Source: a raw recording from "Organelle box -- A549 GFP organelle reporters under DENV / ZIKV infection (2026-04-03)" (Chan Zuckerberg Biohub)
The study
Live human A549 lung adenocarcinoma cells, each well carrying one GFP-tagged organelle marker, were imaged in 3D every 6 h on a spinning-disk confocal in two uninfected wells, a Dengue virus well and a Zika virus well. The collection pairs organelle reporters with label-free phase across infection conditions.

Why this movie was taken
It is one of 9 fields from the Zika virus well (D3) with this marker; nobody chose it for what it shows. Left: GFP-tagged PNPLA2, a lipid droplet marker, as a maximum projection that may not span the whole cell depth; shown reduced in size, with gamma 0.7 and fixed contrast, so the brightest parts can saturate. Right: label-free phase of the same field, one plane, reconstructed from brightfield. 0.352 µm per pixel. Only 4 frames, at 0, 6, 12 and 18 h after the first frame; filming began a few hours after virus was added, exact delay and dose not given. No channel reports which cells are infected. Cells can move, divide or detach unseen between frames. Bleaching, drift and focus are uncorrected. Fields of one well may overlap and are not independent replicates.

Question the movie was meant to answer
In a well given Zika virus, do the PNPLA2-GFP signal and the cells' number, shape and phase texture change over 18 h, and if so how?

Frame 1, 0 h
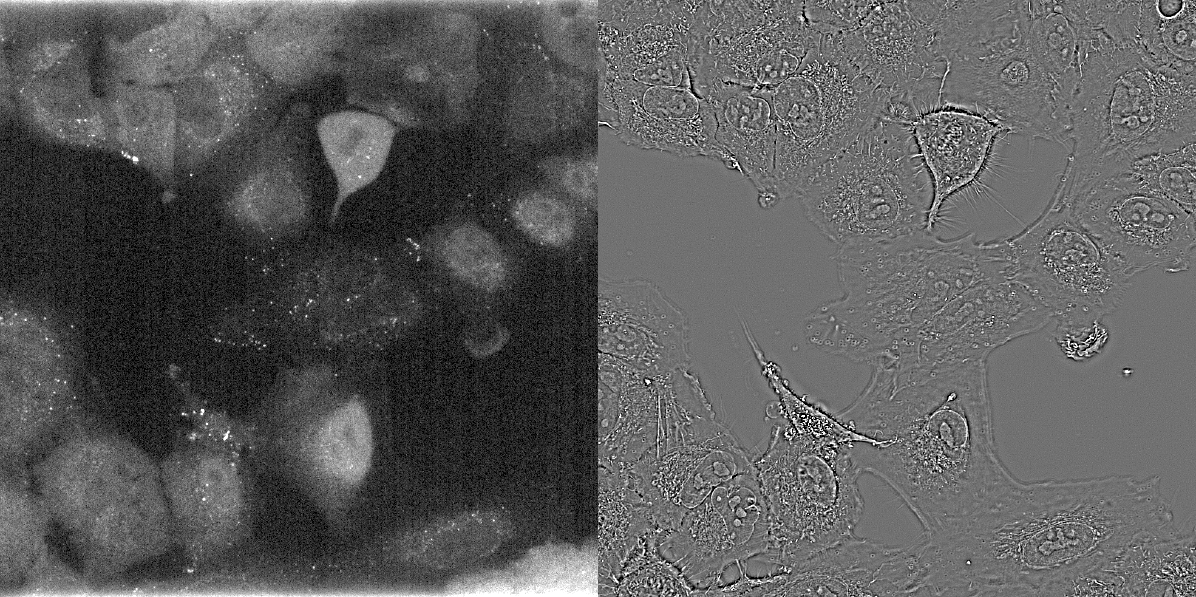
These A549 cells, a lung epithelial tumour line, store spare fatty acids as triglyceride in lipid droplets that bud from the ER. PNPLA2 (ATGL) carries out the first step of releasing them: it docks on droplets and cuts triglyceride, feeding mitochondria and membrane synthesis. Part of it is known to sit off droplets in the cytoplasm and ER, so the GFP reports the enzyme's amount and location, not its activity or the total fat stored. Zika virus replicates on remodelled ER membranes, and flaviviruses are known to draw on host lipids, so the experiment asks whether infection shifts this enzyme or damages the cells.

At this first time point most cells are well spread and adherent, in islands separated by bare substrate, with clear nuclei, nucleoli and granular cytoplasm in phase. PNPLA2-GFP is mostly a diffuse haze that varies several-fold between cells, with small puncta in some. The puncta stand nearly alone in a dim, flat central territory, probably two adjoining cells, where many match small refractile dots in phase, as droplets should. One bright, compact triangular cell bristles with thin fibres, probably retraction fibres from a cell pulling in its edges. A slender, puncta-rich cell has blebbed margins, and a crescent of ruffled membrane folds back from a cell edge at the right-hand gap. Such shapes occur in uninfected cultures too, so none identifies infection.

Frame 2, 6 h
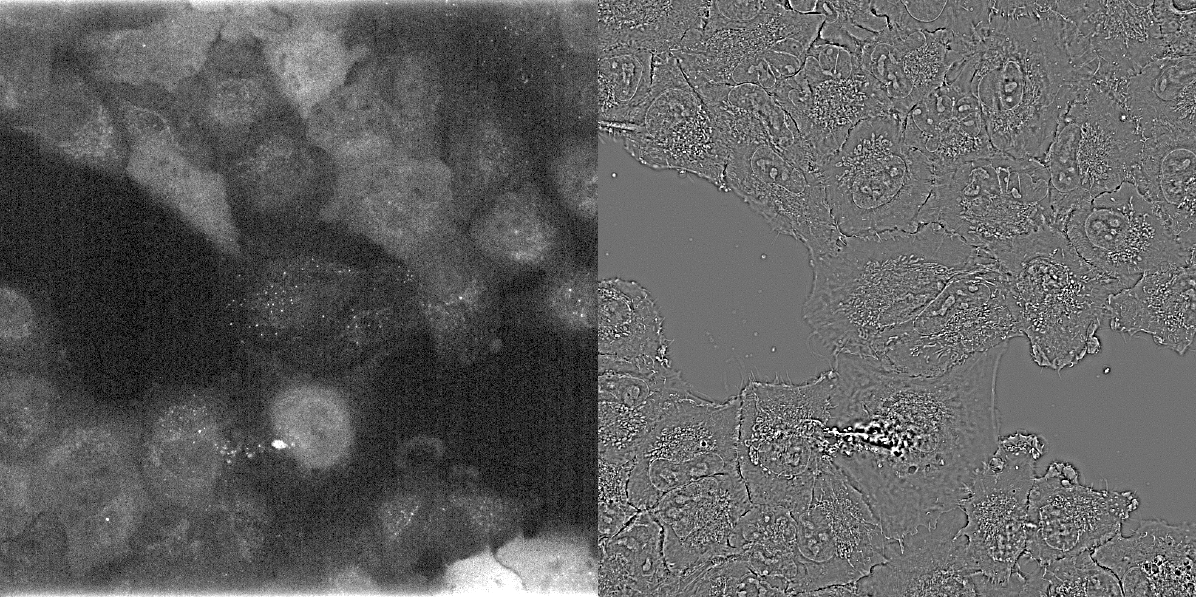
The cells are mostly still healthy and spreading: the upper island has closed the gap that surrounded the bristly triangular cell, and its members now meet edge to edge with intact nuclei. The triangular cell is no longer recognisable, but flat cells of moderate PNPLA2-GFP haze occupy its neighbourhood and a brighter one lies nearer the top. It may have respread, divided or moved away, so its earlier retraction need not have meant death.

The slender, puncta-rich cell has a different outcome. Near its former position, dense, irregular granular material now lies on or against the flat neighbour, with one large PNPLA2-GFP clump and a trail of puncta. This is probably its collapsed remnant, perhaps being engulfed, though the transition was unseen. The clump therefore cannot be read as new droplet growth in a living cell.

Across the other cells, distinct puncta fall by nearly half, from about 8.5 to 4.7 per 1000 µm² of cell, while the haze does not fall, so bleaching is an unlikely cause. Droplets may have been consumed, or may lie outside the projected depth. The dim central territory keeps its small, redistributed puncta. Along the right-hand gap, cell margins look ruffled or blebbed, consistent with edge remodelling. One probable death cannot be assigned to Zika, and widespread cytopathic damage is absent.

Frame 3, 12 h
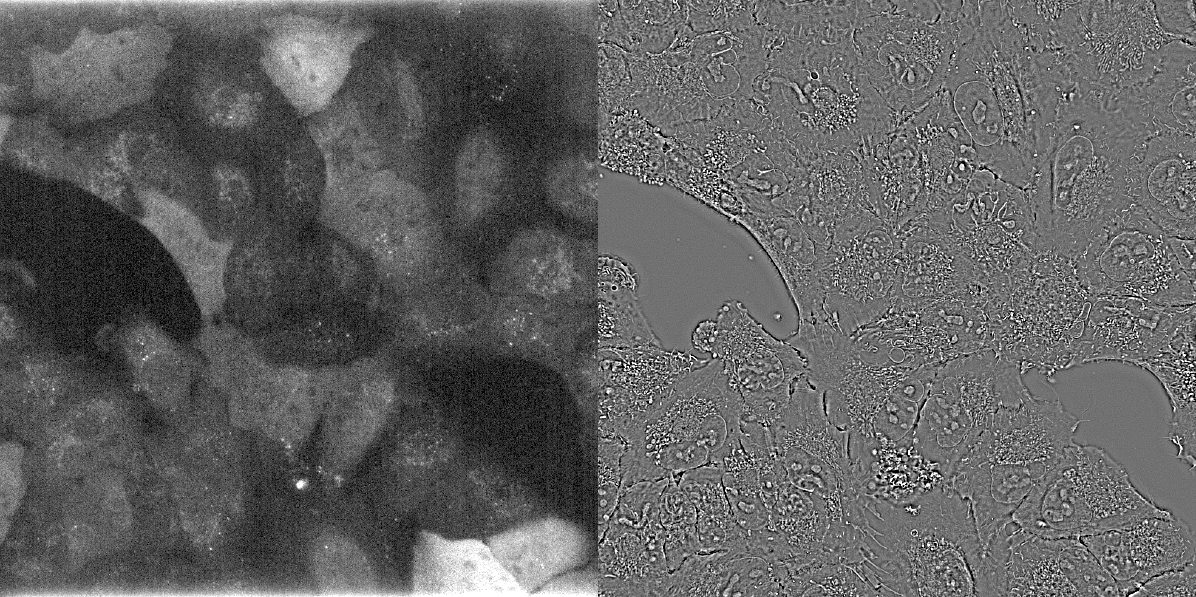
The two islands have joined into a nearly continuous sheet, leaving two smaller pockets of bare substrate; open ground has roughly halved in six hours, to about 9% of the field. Spreading, migration and probably division all contribute. Where one flat cell with a single rounded PNPLA2-GFP body lay, two adjacent cells now carry similar moderate haze; they may be its daughters, though mitosis went unseen.

The upper rims of both gaps are now smooth, inward-curving arcs, and one PNPLA2-rich cell is bent along the left gap. In other epithelia concave edges close by purse-string contraction of actomyosin (PMC12527913), a likely explanation here, though some free edges were already smooth and concave earlier. Ruffled or blebbed lobes persist on the lower side of the left gap, so its cells are still remodelling. Loss of most blebbed margins beside the right gap supports edge remodelling over death.

The dense remnant is now a compact granular mass among living cells and keeps its PNPLA2-GFP clump, fitting slow clearance or persistent attached debris.

The dim central territory shows about half as many puncta, while several other cells have perinuclear clusters. With cells rearranging, this does not demonstrate droplet consumption, and neither a field-wide PNPLA2 shift nor widespread cytopathic damage is evident.

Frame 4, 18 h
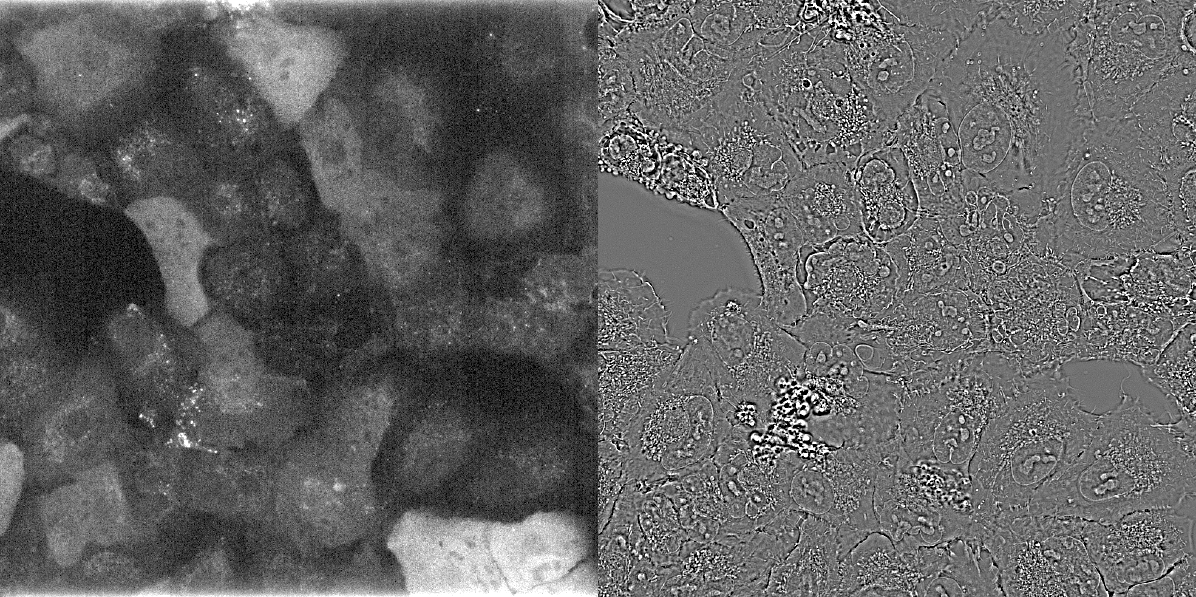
The sheet is still closing its gaps, but several cells within it have now pulled in and local damage is more evident. Flat, nucleated cells have spread across much of the right pocket and the left gap has narrowed, leaving about 4% of the field bare, so most cells remain adherent and motile.

Beside the left gap, a coarse granular mass has appeared among living cells, with intense PNPLA2-GFP puncta and a short trail. It is probably a second cell's remains: the earlier remnant seems still to be near its old place, as another granular mass within a hazy cell, now with only a softer GFP clump, which would fit engulfment and degradation. More debris lies at the upper edge.

Along the left gap two adjacent cells are compact and blebbed at the margin but keep recognisable nuclei and perinuclear PNPLA2-GFP. At least three more, in the sheet's centre and near the right edge, have sharp or blebbed outlines and some have pulled away from neighbours. They may be retracting, beginning to die or, for the gap-edge pair, recently divided.

Perinuclear puncta are conspicuous in some cells, but neither puncta per cell area nor haze rises across the field. Uninfected fields at this time include rounded, bristly cells but almost no coarse granular remains, so Zika is a plausible cause, unproven in individual cells.

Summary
A549 cells store triglyceride in lipid droplets, and PNPLA2 docks there to begin releasing fatty acids. Its GFP reports the enzyme's amount and location, not lipolysis. At 0 h the cells form separated islands, with PNPLA2 mostly a diffuse haze varying several-fold between cells, plus scattered puncta. By 6 h the upper island has closed around the site of the bristly triangular cell, distinct puncta have fallen by nearly half per cell area, and a dense granular mass with a PNPLA2 clump lies near the slender cell's former position, probably its remains. By 12 h the islands have largely joined, and smooth, inward-curving arcs line the upper rims of the remaining gaps, probably under contractile tension. By 18 h only about 4% of the field is bare, but a coarse, puncta-rich granular mass, another softer one and upper-edge debris are present, and at least five nucleated cells, including a pair at the left gap, look contracted or blebbed. Spreading and local damage thus proceed side by side. Division probably contributes to filling, but no mitosis was caught.

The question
Partly: the movie shows changes but cannot attribute any single cell's fate to Zika. Bare substrate falls from about 27% to 4%, and cell number probably rises, though migration may contribute; three uninfected fields fill in the same way. PNPLA2-GFP haze shows no sustained shift, and puncta per cell area fall from about 8.5 to 4-5 per 1000 µm², mostly by 6 h; uninfected fields also lose half or more by 18 h, so neither points to infection. Zika lowered ATGL in neural cells at 48 h (PMC9992922), but no such loss appears here by 18 h. Shape and phase texture differ more. At 18 h all three Zika-well fields examined contain coarse granular remains and contracted cells; the uninfected fields have almost no such remains, although one had shrunken cells at 12 h and another had rounded, bristly cells at 18 h. Rounding of A549 cells from about 24 h after Zika at high dose (PMC9431523) makes a viral cause plausible. With one Zika well and no infection marker, a well effect or ordinary culture death is not excluded.

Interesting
1. A very bright group at the lower right, and a bright cell near the top from 6 h, seem to keep their high haze. PNPLA2-GFP level may be a stable, inherited property of each cell. Moderately sure, since identities are inferred across six-hour gaps. Test: track lineages every 10 min and sort bright and dim cells to see whether the difference persists.

2. Neighbours may engulf dying cells, as airway epithelial cells can (PMC7448217): the dense remnant becomes compact by 12 h, and a softer GFP clump lies within a hazy cell at 18 h. Low to moderate confidence; attached or moved debris would look similar. Test: label membranes and lysosomes, image in 3D, and block engulfment.

3. The dim central territory has puncta with little haze at 0 and 6 h, whereas many brighter cells show mainly haze. Droplet binding may saturate, leaving excess enzyme diffuse. Low confidence, because cell thickness affects haze. Test: stain droplets with a neutral-lipid dye and relate bound fraction to total GFP per cell.

